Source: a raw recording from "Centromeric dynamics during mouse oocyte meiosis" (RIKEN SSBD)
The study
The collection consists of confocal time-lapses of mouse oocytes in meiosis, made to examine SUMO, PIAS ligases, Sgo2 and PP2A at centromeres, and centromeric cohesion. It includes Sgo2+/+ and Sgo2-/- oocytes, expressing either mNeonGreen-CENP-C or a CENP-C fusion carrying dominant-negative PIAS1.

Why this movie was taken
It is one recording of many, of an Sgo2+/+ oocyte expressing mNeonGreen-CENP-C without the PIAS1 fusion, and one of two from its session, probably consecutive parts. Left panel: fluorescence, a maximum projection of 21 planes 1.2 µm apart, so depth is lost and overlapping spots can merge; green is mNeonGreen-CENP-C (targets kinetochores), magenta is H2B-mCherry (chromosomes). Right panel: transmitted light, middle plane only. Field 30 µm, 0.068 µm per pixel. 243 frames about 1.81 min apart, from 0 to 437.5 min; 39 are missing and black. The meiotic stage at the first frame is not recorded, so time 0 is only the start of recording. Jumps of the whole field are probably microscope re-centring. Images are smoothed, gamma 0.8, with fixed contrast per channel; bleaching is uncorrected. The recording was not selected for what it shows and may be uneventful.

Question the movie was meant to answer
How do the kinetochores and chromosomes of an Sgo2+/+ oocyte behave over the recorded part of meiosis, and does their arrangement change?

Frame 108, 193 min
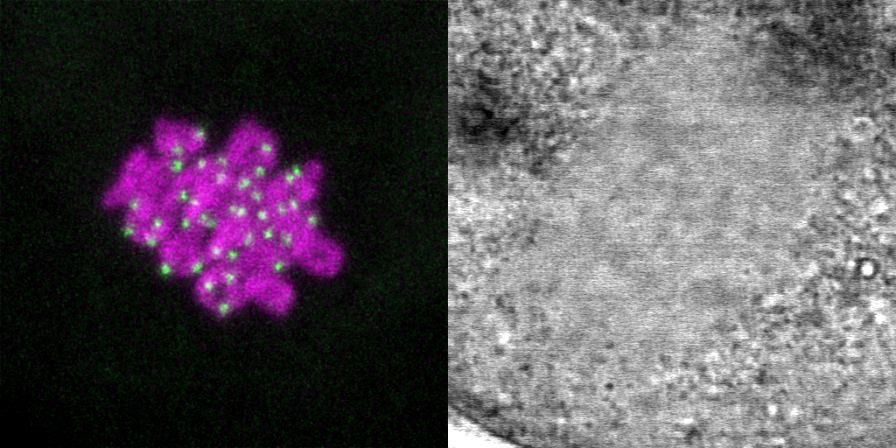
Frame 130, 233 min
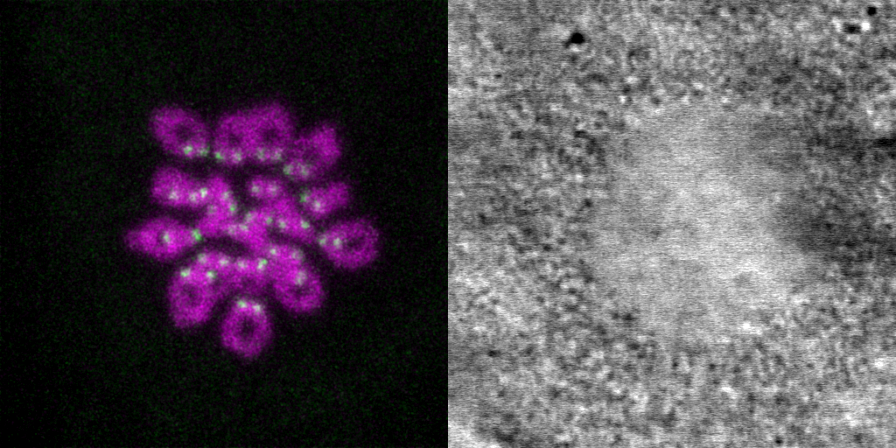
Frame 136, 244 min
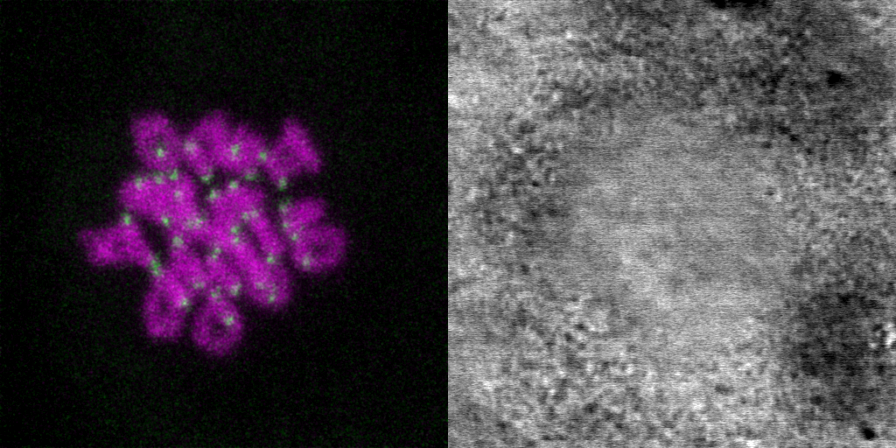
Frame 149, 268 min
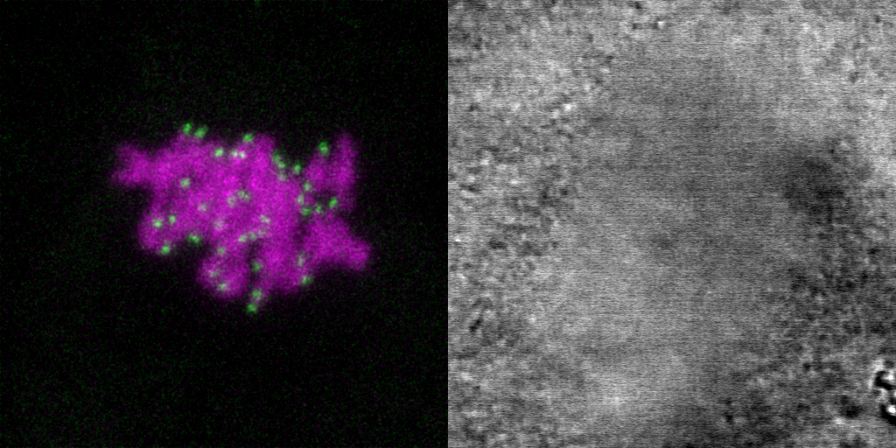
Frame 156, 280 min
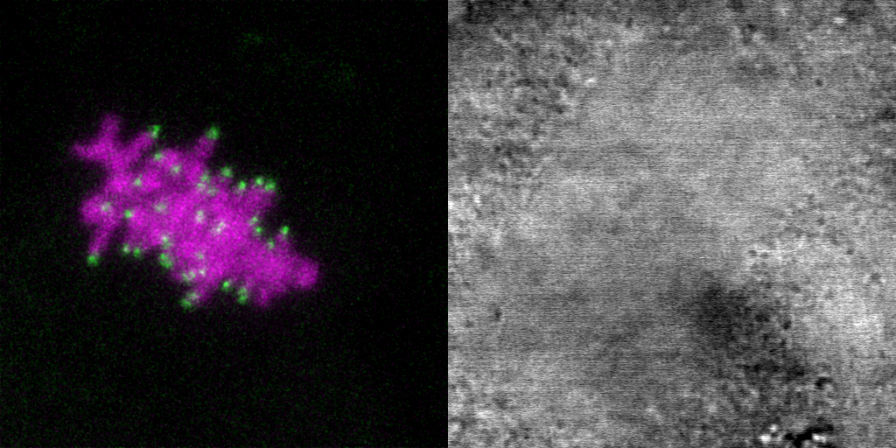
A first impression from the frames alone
The spindle axis may swing through the end-on view and out the other side, exchanging its poles in projection, rather than tipping and returning. Seen: side view near 174 min, rosette near 224-233 min, side view again by 275 min. The shared offset of the CENP-C pairs seems to turn in one sense throughout: oblique before the rosette, shallower at 212-224 min, near horizontal at 233, oblique the other way at 237-244, steep by about 262, then close to the starting slant at 275. Geometry: an axis that nods up and returns by the same path should retrace its offset direction, whereas one passing close to the line of sight and continuing turns its projection by about 180 degrees. The notes call this tipping back; the offsets favour a near-complete flip lasting about 100 min. Rim bivalents keep roughly the same positions around the rosette, which argues against simple spinning about the spindle axis. Inference: a large rotation of the spindle or the whole oocyte without loss of bi-orientation.

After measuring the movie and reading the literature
Mouse egg's chromosome plate may turn right over
In one mouse egg cell the chromosome plate probably turned past the end-on view and out the other side rather than tipping and coming back, and because the nearest cell edge also changed sides, the whole cell may simply have rolled in the dish.

The first reader proposed that the metaphase plate of this Sgo2+/+ oocyte swings through the end-on view and out the other side. I find that likely, not proven. The decisive test, homologue vectors in the original z-stacks, could not be run; two frames at the turning point (127-128) are black; and kinetochore brightness failed as an identity label.

About 40 CENP-C spots are present per frame, one per homologue, so aligned pairs in the rosette report the tilt of the spindle axis. At frame 130 all 40 spots form 20 pairs with one shared 1.4 um offset. Followed in time, this offset shrinks from 36 px near +45 degrees (frames 120-123) to 20 px at 129-130, where it crosses the horizontal, and grows to 46 px at -70 degrees by 142 (single-frame maxima agree near the rosette). It does not pass through zero. A nod would retrace the direction. A retracing path scores 2.8-6.9 units lower and needs all partners exchanged across the black frames.

The last leg, frames 142-153, rests on H2B plate shape alone, which keeps turning the same way to the side view while the image turns in-plane by under 30 degrees. Three results weaken this leg: pair paths tie after about frame 148, the rigid-plate tracker becomes inconsistent after about 144, and the same H2B measure gave a false turn in movie L2, although there the plate was near-round.

The cause is untested. The nearest cortex lies below the chromosomes before the turn and above them after it, so the simplest reading is that the oocyte rolled and carried its spindle. Against rigid rolling, the projected angle between the near pole and the cortex changes from roughly 15-20 to 50 degrees, and no cortex could be fitted in frames 134-164. A spindle flipping inside a still cell remains at about 0.1.

Of five other movies, one Sgo2-/- recording may show a passage that later reverses, with insecure identity; four do not show it. This is one event in one cell and supports no statement about wild-type or Sgo2-/- oocytes in general.

The source paper was not found. The nearest paper opened, PMC8077531, says that the mouse meiosis I spindle does not rotate in metaphase; this movie conflicts with it only if the cell stayed still. The practical lesson is modest: in such projections, which pole is 'up' should not be assumed constant.

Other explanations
1. Nod and return, partners reassigned across black frames 127-128: about 15%. For: score margin only 2.8-6.9 units; no identity label. Against: it needs a ~36 px reversal in about 5 min where the offset is otherwise slow and smooth; one rim ring, read by eye from a check, turns the same way.
2. Crossing, then return to the starting side after about frame 146: about 8%. For: pair paths there tie and the H2B axis failed in L2. Against: the plate is clearly elongated by then (ratio 0.77 to 0.46), so the H2B angle is more trustworthy than in the near-round L2 case.
3. In-plane spin: under 3%.
4. Sister pairs, not homologues: under 3%.
5. Spindle turning inside a still oocyte: about 12%; the cortex moved too, so migration would also be needed.
6. Stage re-centring: translates only, cannot turn the axis.
PROJECTION: a maximum projection hides depth and a fixed view of a nod and a flip can look identical, so projection can make rival 1 or 2 look like a flip. It would not by itself create a smoothly turning offset. Smoothing can merge spots closer than a few px, not the 20 px minimum. Missing frames are the main danger.

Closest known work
PMC8077531 (opened, passages), the nearest: states that the mouse meiosis I spindle 'does not undergo oscillatory movements or rotation during metaphase' and migrates straight to the closest cortex. Same: mouse meiosis I spindle. Differs: here the axis turns in the laboratory frame; this would contradict that paper only if the cell did not roll. What is left as new is one apparent end-over-end turn in the camera frame, cause untested.
PMC6959240 (opened, passages): FMN2-actin spindle migration; its model includes spindle rotation; the passages read report no end-over-end turn.
PMC8448345 (search abstract only, not opened): spindle rotation in meiosis II, a different stage.

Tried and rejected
Plain pair-displacement histograms: noisy except near end-on. Whole-period path: flip and nod tie. Rigid-plate tracker: reproducible for about 102-142, inconsistent after about 144. Brightness as homologue label: failed its adjacent-frame controls. Offset deviations correlate 0.40 across the gap but cannot test a swap. H2B minor axis alone: false turn in L2. Faint green streaks, lower left at 102-108 and upper right from about 150, as a pole marker: not continuous, and faint lower-left signal also appears later. Texture registration: NCC about 0.2 in all periods, uninformative.

